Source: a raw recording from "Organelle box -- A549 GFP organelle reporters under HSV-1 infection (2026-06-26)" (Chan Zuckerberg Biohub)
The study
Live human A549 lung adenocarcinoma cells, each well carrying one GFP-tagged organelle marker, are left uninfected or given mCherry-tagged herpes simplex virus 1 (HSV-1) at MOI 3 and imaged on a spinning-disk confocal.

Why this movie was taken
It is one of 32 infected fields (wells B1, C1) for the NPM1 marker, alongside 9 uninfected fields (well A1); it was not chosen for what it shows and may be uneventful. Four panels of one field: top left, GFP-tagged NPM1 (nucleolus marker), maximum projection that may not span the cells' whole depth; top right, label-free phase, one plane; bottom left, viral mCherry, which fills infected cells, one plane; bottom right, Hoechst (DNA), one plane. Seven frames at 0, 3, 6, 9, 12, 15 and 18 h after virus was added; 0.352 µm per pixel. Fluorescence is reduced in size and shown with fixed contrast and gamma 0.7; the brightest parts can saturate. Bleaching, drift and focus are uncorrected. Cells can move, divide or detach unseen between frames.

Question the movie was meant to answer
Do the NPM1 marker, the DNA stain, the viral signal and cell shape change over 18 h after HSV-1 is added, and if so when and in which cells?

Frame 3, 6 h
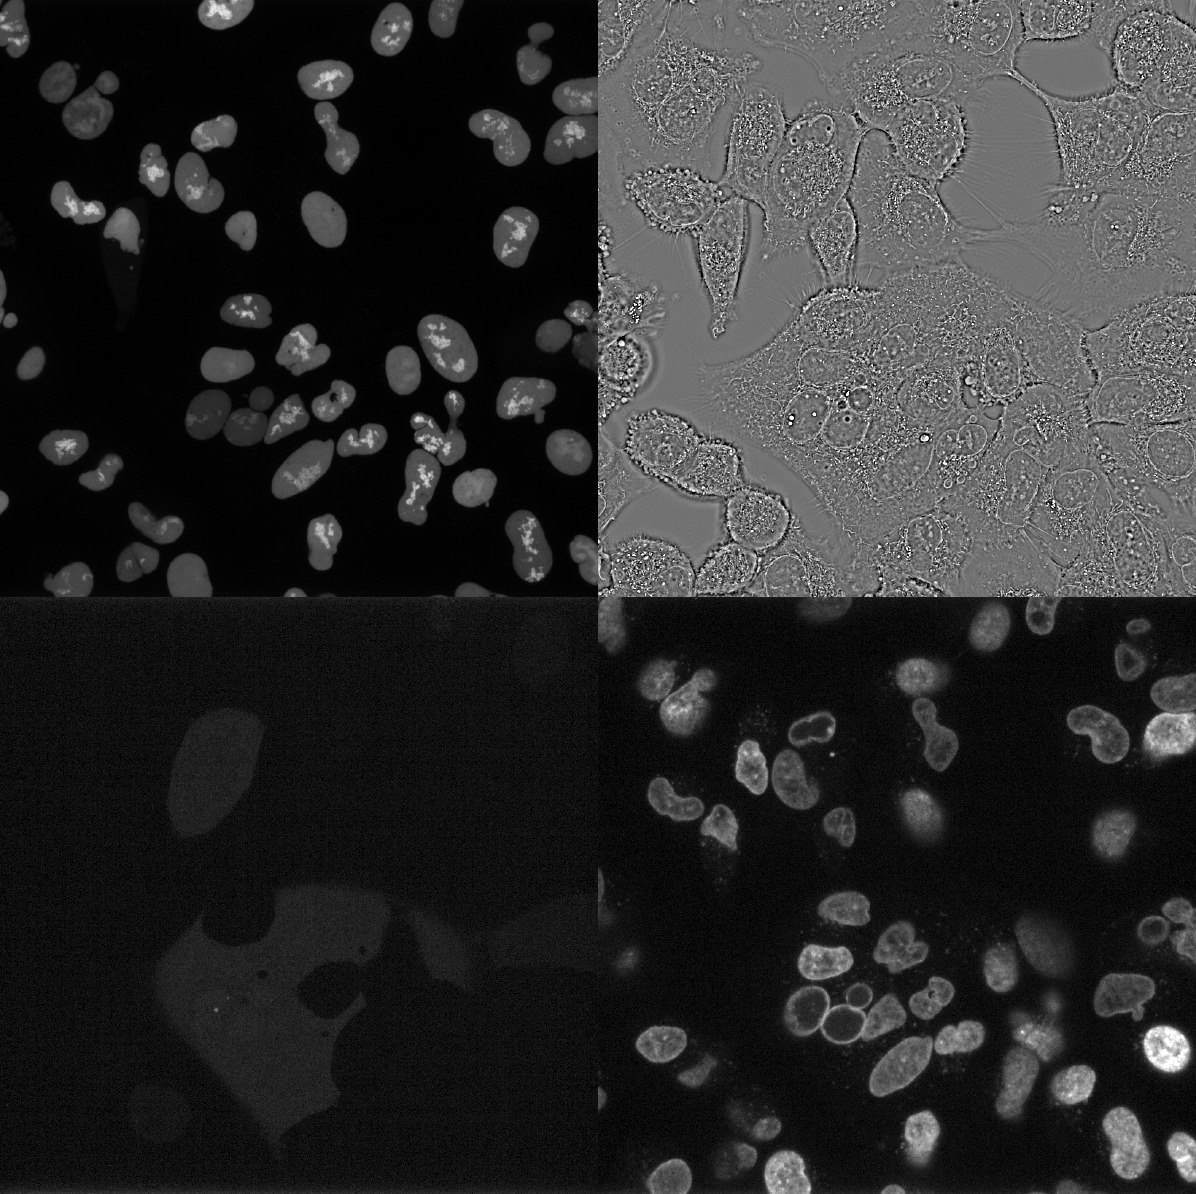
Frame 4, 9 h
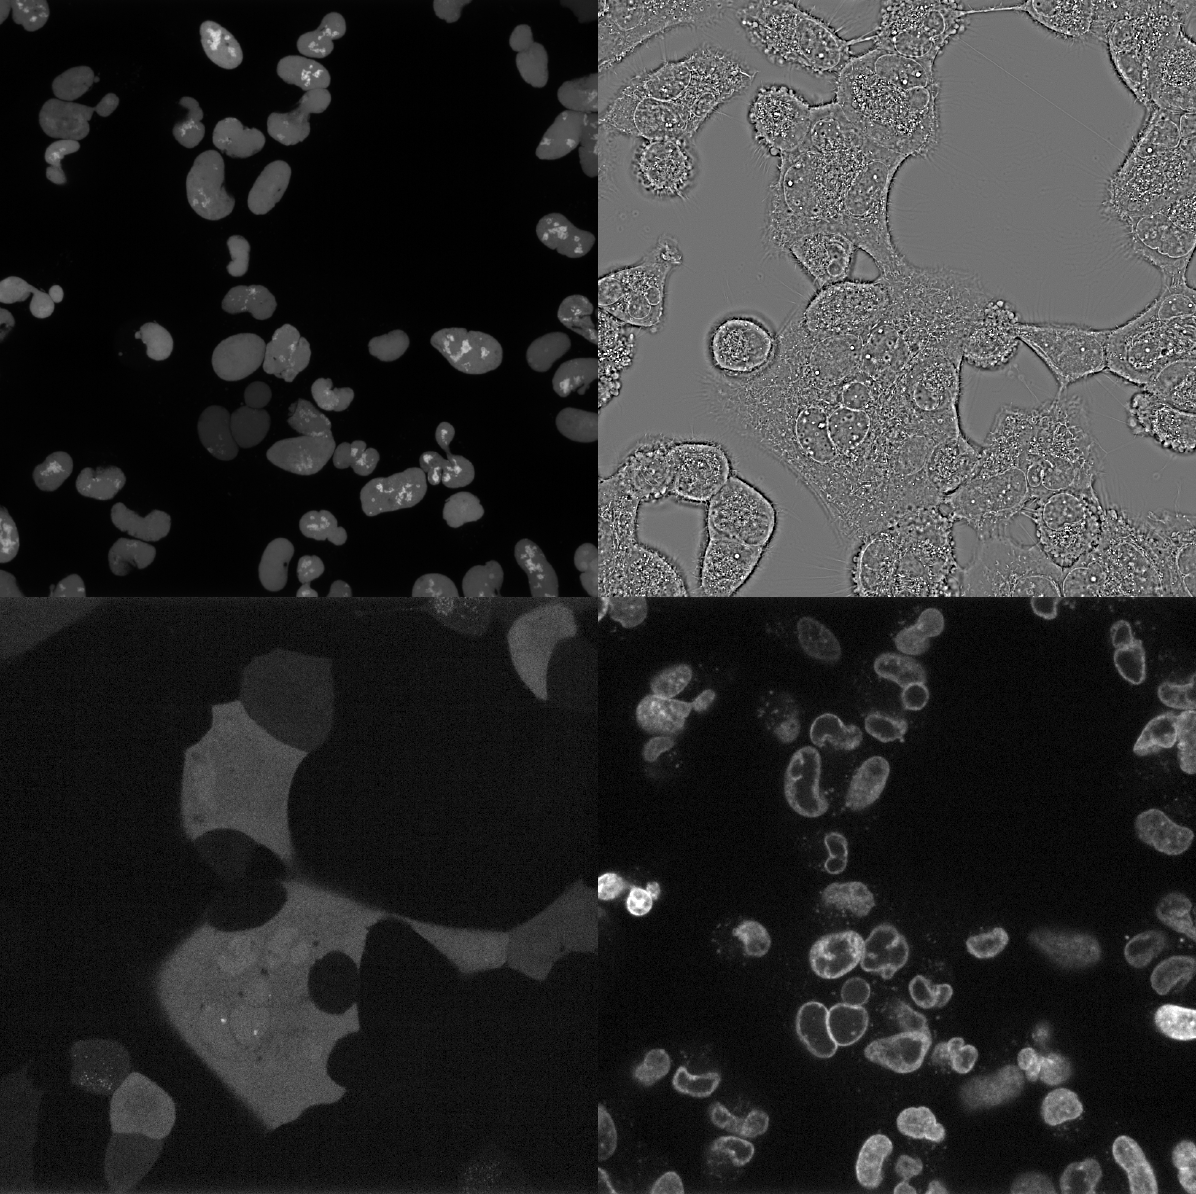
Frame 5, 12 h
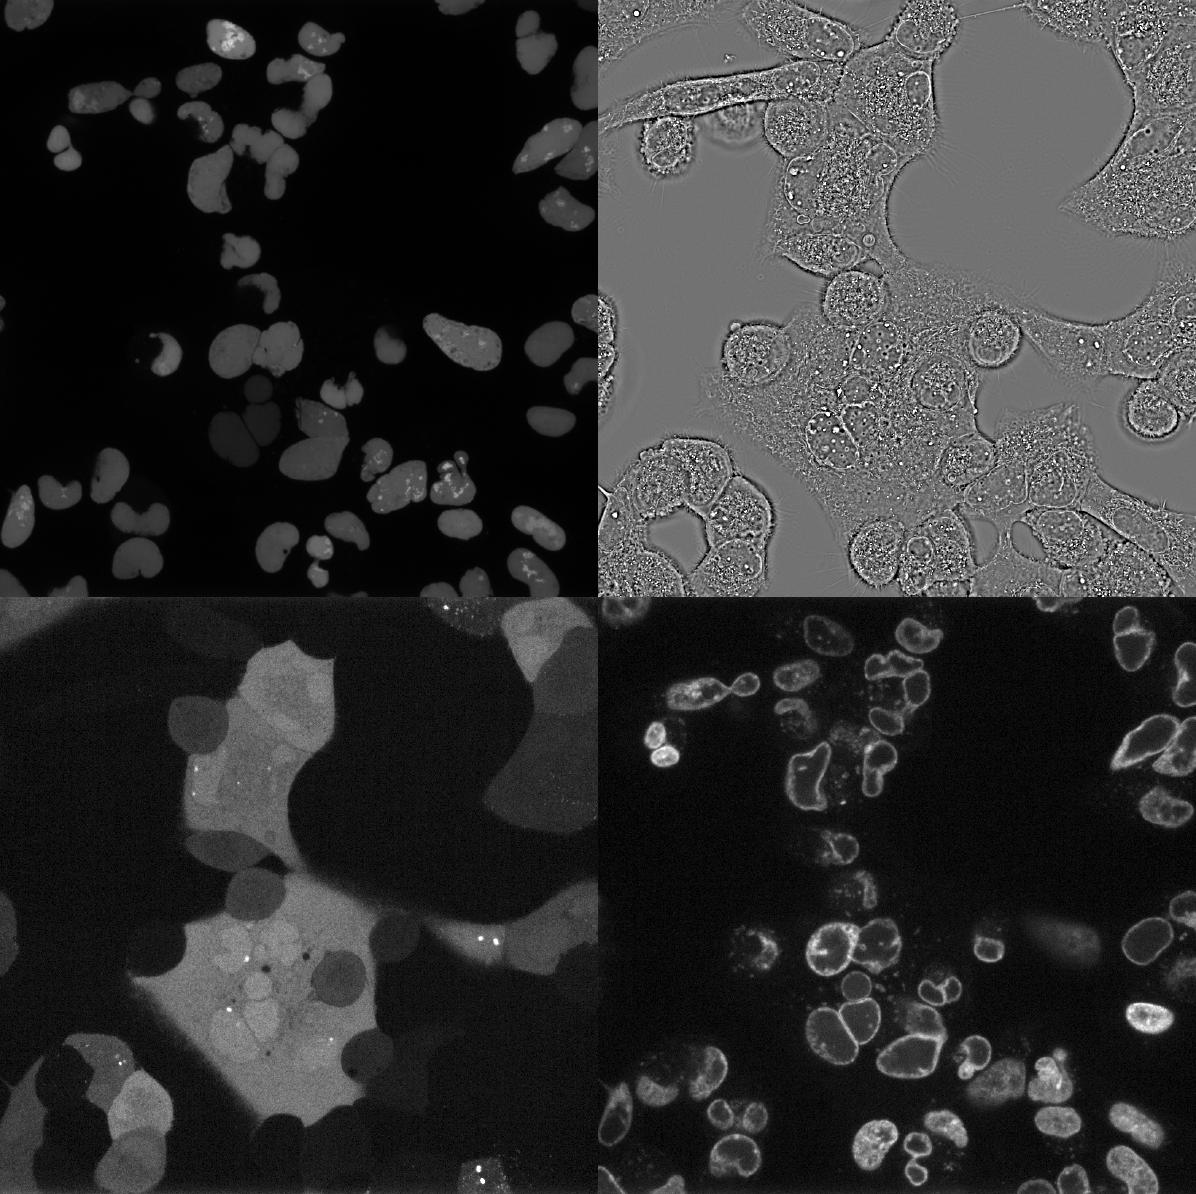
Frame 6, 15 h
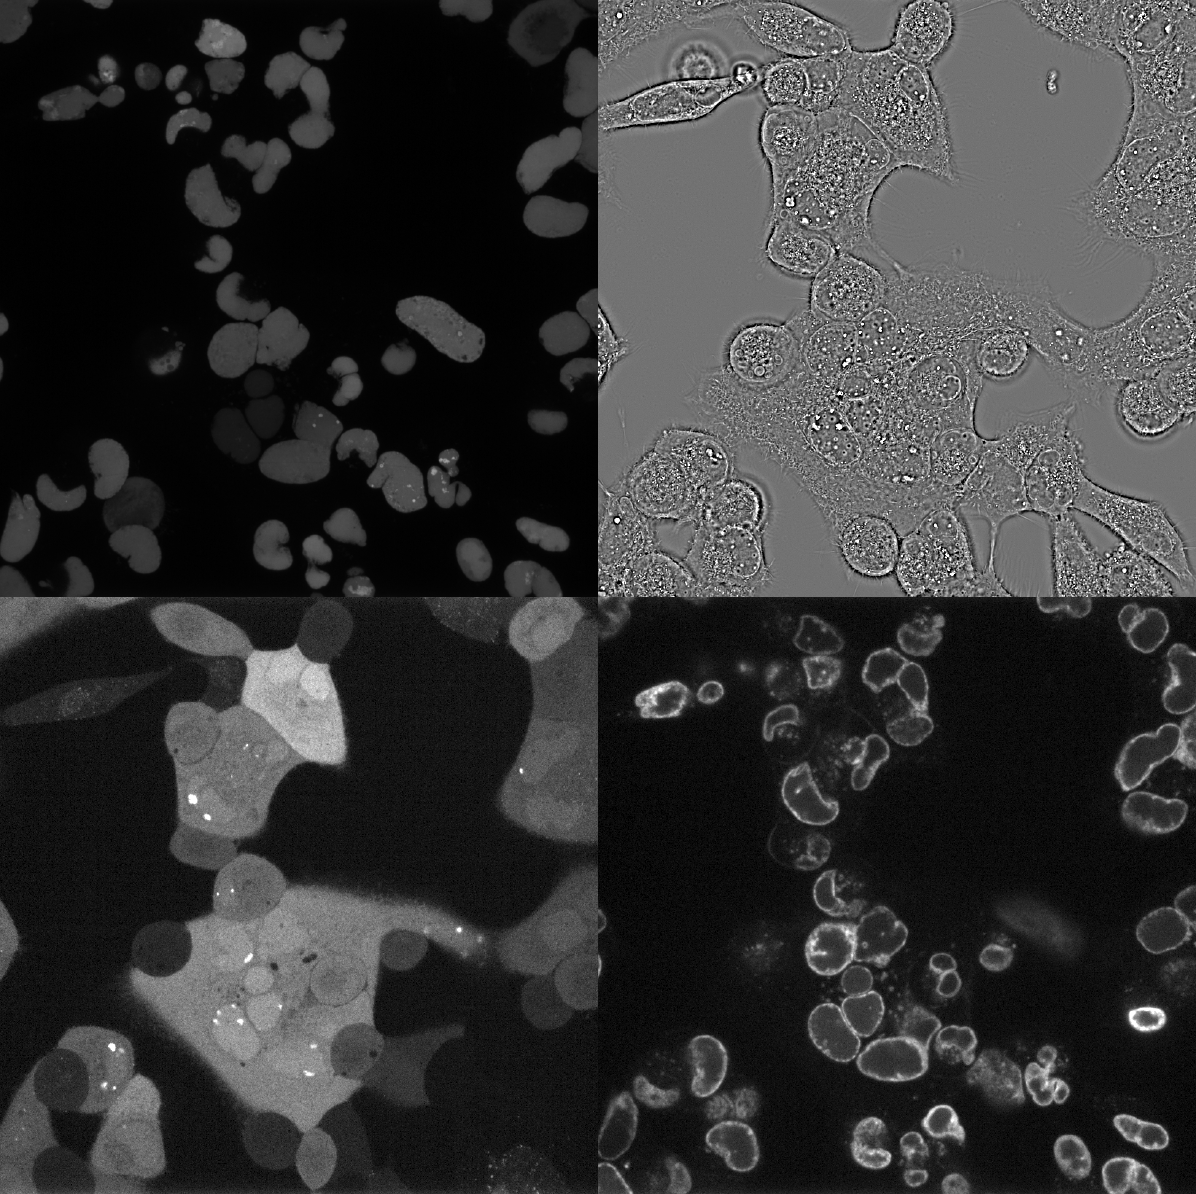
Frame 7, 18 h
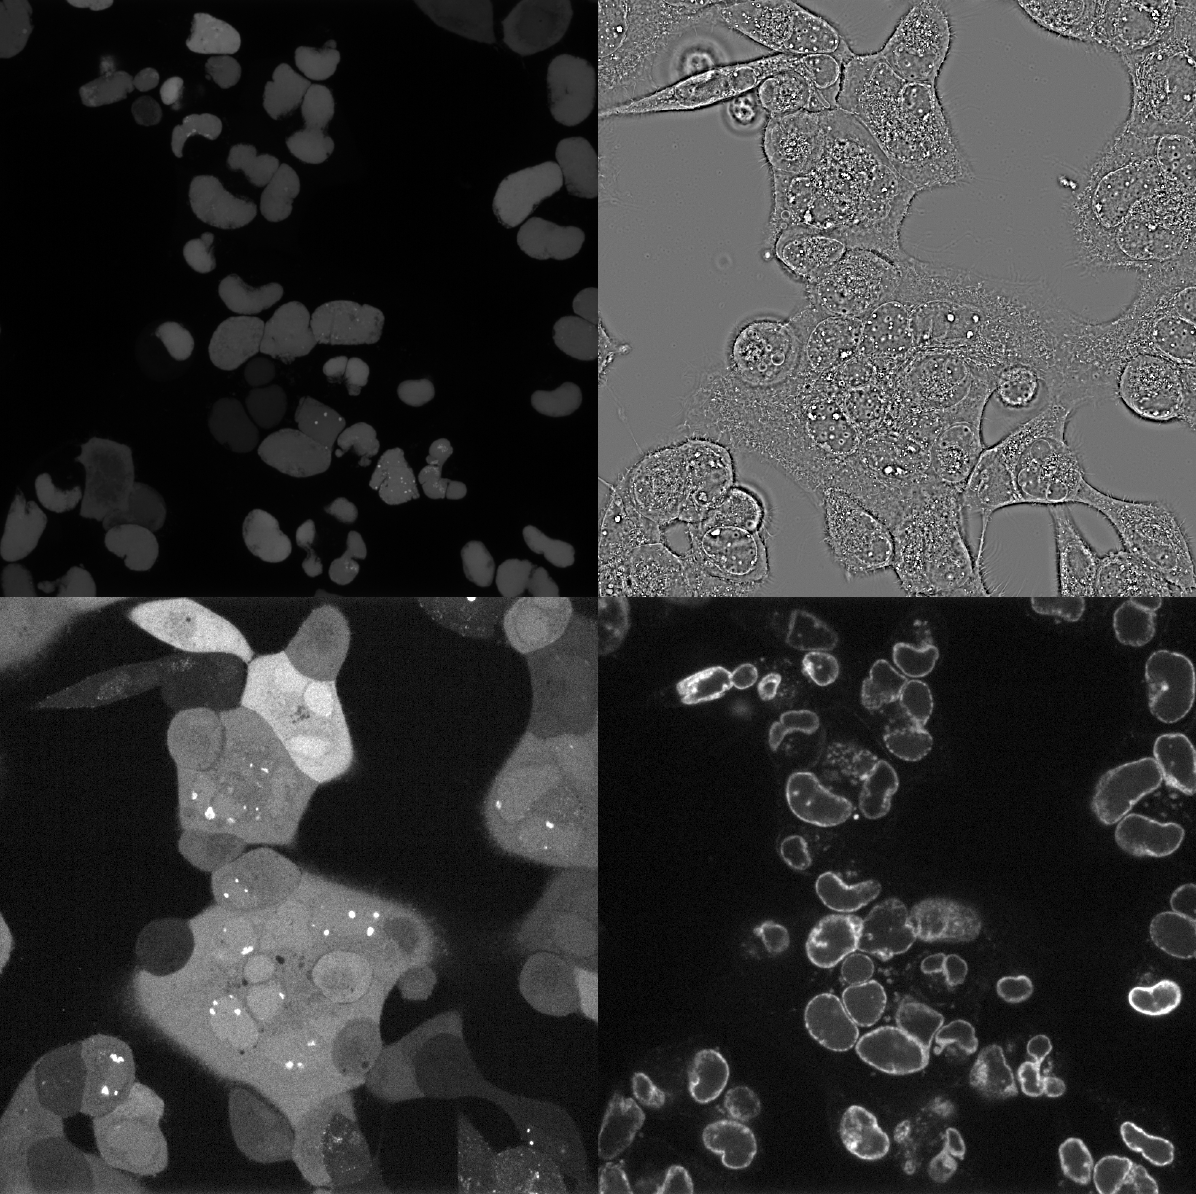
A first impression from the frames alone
NPM1 leaves the nucleus in a few infected cells and can become lower over the nucleus than in the cytoplasm while Hoechst still outlines the nucleus. Seen: a little cytoplasmic NPM1 in one lower-left cell at 12 h, two cells filled with NPM1 at 15 h and four at 18 h. NPM1 looks lower over some of these nuclei, although Hoechst shows them uncondensed and outlined. Known: pore damage and envelope impairment have been reported late in HSV-1 infection. Inference: a simple leak should tend to equalise NPM1, so a darker nucleus hints at failed import, lost nuclear binding sites, or exclusion by replication compartments. Most nuclei as remodelled as these keep their NPM1, so this seems to be a separate late step.

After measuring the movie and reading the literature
Late herpes-infected nuclei spill NPM1 into the cytoplasm
Late in herpes infection, a minority of cells lose much of their nuclear NPM1 protein to the cytoplasm although the nucleus keeps its DNA outline; in most of the cells measured NPM1 ends up roughly even or still higher over the nucleus, and in only 2 or 3 of 12 does it look lower there.

Two tests could not be run: the 3D GFP stack, which alone would prove that these nuclei are depleted, and an envelope marker or inert size reporter, which alone would prove a leak. What follows is what was seen without them.

In this HSV-1 field most nuclei lose their nucleolar NPM1 pattern yet keep the protein inside a Hoechst ring. A few go further. The reader's four cells are there at the stated times. In the upper-right cell NPM1 is nuclear at 12 h and cell-wide at 15 h, with nuclear GFP down about threefold. Summed projected signal in six such cells is 0.67-1.25 of its earlier value, broadly a redistribution.

The darker nucleus is true of few cells. Of 12 released cells measured in four infected movies, 2 are clearly inverted (0.61 and 0.70) and a third is borderline (0.76-0.83); the other 9 lie at about 0.95 or above. Both clear cells drift back towards equality by 18 h. Envelope-free mitotic controls already reach 0.83. A maximum projection should raise the nuclear reading, so it should hide inversion, but nucleus and cytoplasm may come from different depths; in the B1_5 cell the mCherry plane cuts a smaller outline than the GFP. mCherry over the two low main-movie nuclei is not reduced (1.05-1.22), which speaks against a general optical shadow there.

Release itself repeats in 3 of 3 other infected movies and both infected wells. In two uninfected movies the cells filled with NPM1 whose DNA was in view were mitotic (7 crops); two edge cells were unresolved, and faint cytoplasmic NPM1 occurs around a few decondensed nuclei. Infected cells differ in having uncondensed peripheral DNA and in not recovering: 0 of 8 cells with a later frame regained nuclear NPM1. One B1_3 cell may be a failed mitotic exit.

The best reading is late failure of the nuclear barrier without effective re-import, in a minority of infected cells. The cause is inferred. Near-equality or partial release in 9 of 12 cells is what a leak predicts; the inverted cells hint at more but are too few to claim a mechanism.

No paper accompanies the data. The nearest I opened, PMC6584977, shows dilated pores and nuclear material protruding through envelope holes in fixed cells; NPM1 redistribution by UL24 is known (PMC3019417). What is left is live, per-cell timing of NPM1 release and its persistence. The most relevant pore-gating paper could not be read. I score it as a repeated new case of a known kind, with the inversion only weakly supported.

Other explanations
1. Mitosis, or mitosis with failed re-import. For: the only clear cause of NPM1-filled cells in controls; one B1_3 cell is rounded with no in-plane DNA at 9 h, then keeps cell-wide NPM1 to 18 h, and could be a failed mitotic exit (1 of 12). The 3-h gap could hide a division. Against: DNA is uncondensed; nuclear shape persists across release in the upper-right, lower-left, upper-edge and one B1_5 cell; several are not rounded. Controls regain nuclear NPM1 by the next frame. 12%.
2. Import failure or active export with an intact envelope. For: predicts N/C below 1 and persistence. Against: a threefold nuclear fall within 3 h and 9 of 12 cells at about 0.95 or above. 15% alone; plausible as a contributor.
3. Dying cells. For: several round up, and up to a third of the summed signal is unaccounted for. Against: mCherry and GFP stay within the cell and DNA is not condensed. Early apoptosis not tested. 7%.
4. Overlap, projection or segmentation artefact. Release: under 3% (same outline in mCherry and phase, nucleus dims together, four movies). For the inversion alone: about 20%, because N and C may come from different depths.
5. New cytoplasmic synthesis. Two of six cells gain summed signal (1.09, 1.25), but the nuclear pool falls at the same time. Under 5%.

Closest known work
Nearest opened: PMC6584977 (passages read). Electron microscopy of HSV-1-infected cells with dilated pores and holes through which nuclear material and capsids protrude, fewer without Us3. Same: late envelope impairment. Left as new: live timing, per cell, of a host nuclear protein redistributing, and its persistence.
PMC3019417 (opened): HSV-1 redistributes B23/NPM1 through UL24; nucleolin is dispersed throughout the nucleus. Same protein and virus; no mention of cytoplasmic NPM1.
PMC5676043 (passages read): live imaging of 400 tagged host proteins in HSV-1-infected H1299 cells every 20 min to 12 h. Reports nuclear foci of SLTM and YTHDC1; no NPM1 release in the passages read, and it ends before most events here.
PMC5378911 (passages read): channels through marginalised chromatin in HSV-1; no leakage passage found.
PMC3814971 (searched for herpes terms only, none found): parvoviruses cause envelope breakdown through mitotic enzymes (abstract).
PMC7575006 (abstract only): NPM1 moves to nucleoplasm and cytoplasm in circovirus infection.
PMC2519620, Hofemeister and O'Hare 2008, on pore gating in HSV-infected cells: directly relevant, not in the open collection, not read.

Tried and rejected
- Fade, saturation or an overlying cell as the cause of release: not supported.
- Ordinary mitosis: explains the resolved controls, not most infected cases.
- Automated count of dim cell-like GFP blobs: 7-11 at 18 h in infected fields and 1-2 in controls at 18 h, but up to 9 in controls at other times, mixing dim nuclei, debris and mitoses; not used.
- Annulus hits touching bright neighbouring nuclei (main 574,87; 585,322; 474,341) and the two-ROI value for main 15 h (134,508) are segmentation errors. One B1_5 cell at 18 h (178,45) gave no cytoplasm region; its 15 h value was used. A further released B1_5 cell at the right edge was not measured.
- mCherry as a leak reporter: rejected, on both sides before release; as an exclusion control it is usable in the two main-movie cells only.
- Frequency per cell not measured: lobed nuclei inflate counts, only 4 of 32 infected and 2 of 9 uninfected fields opened, and fields of one well may overlap.

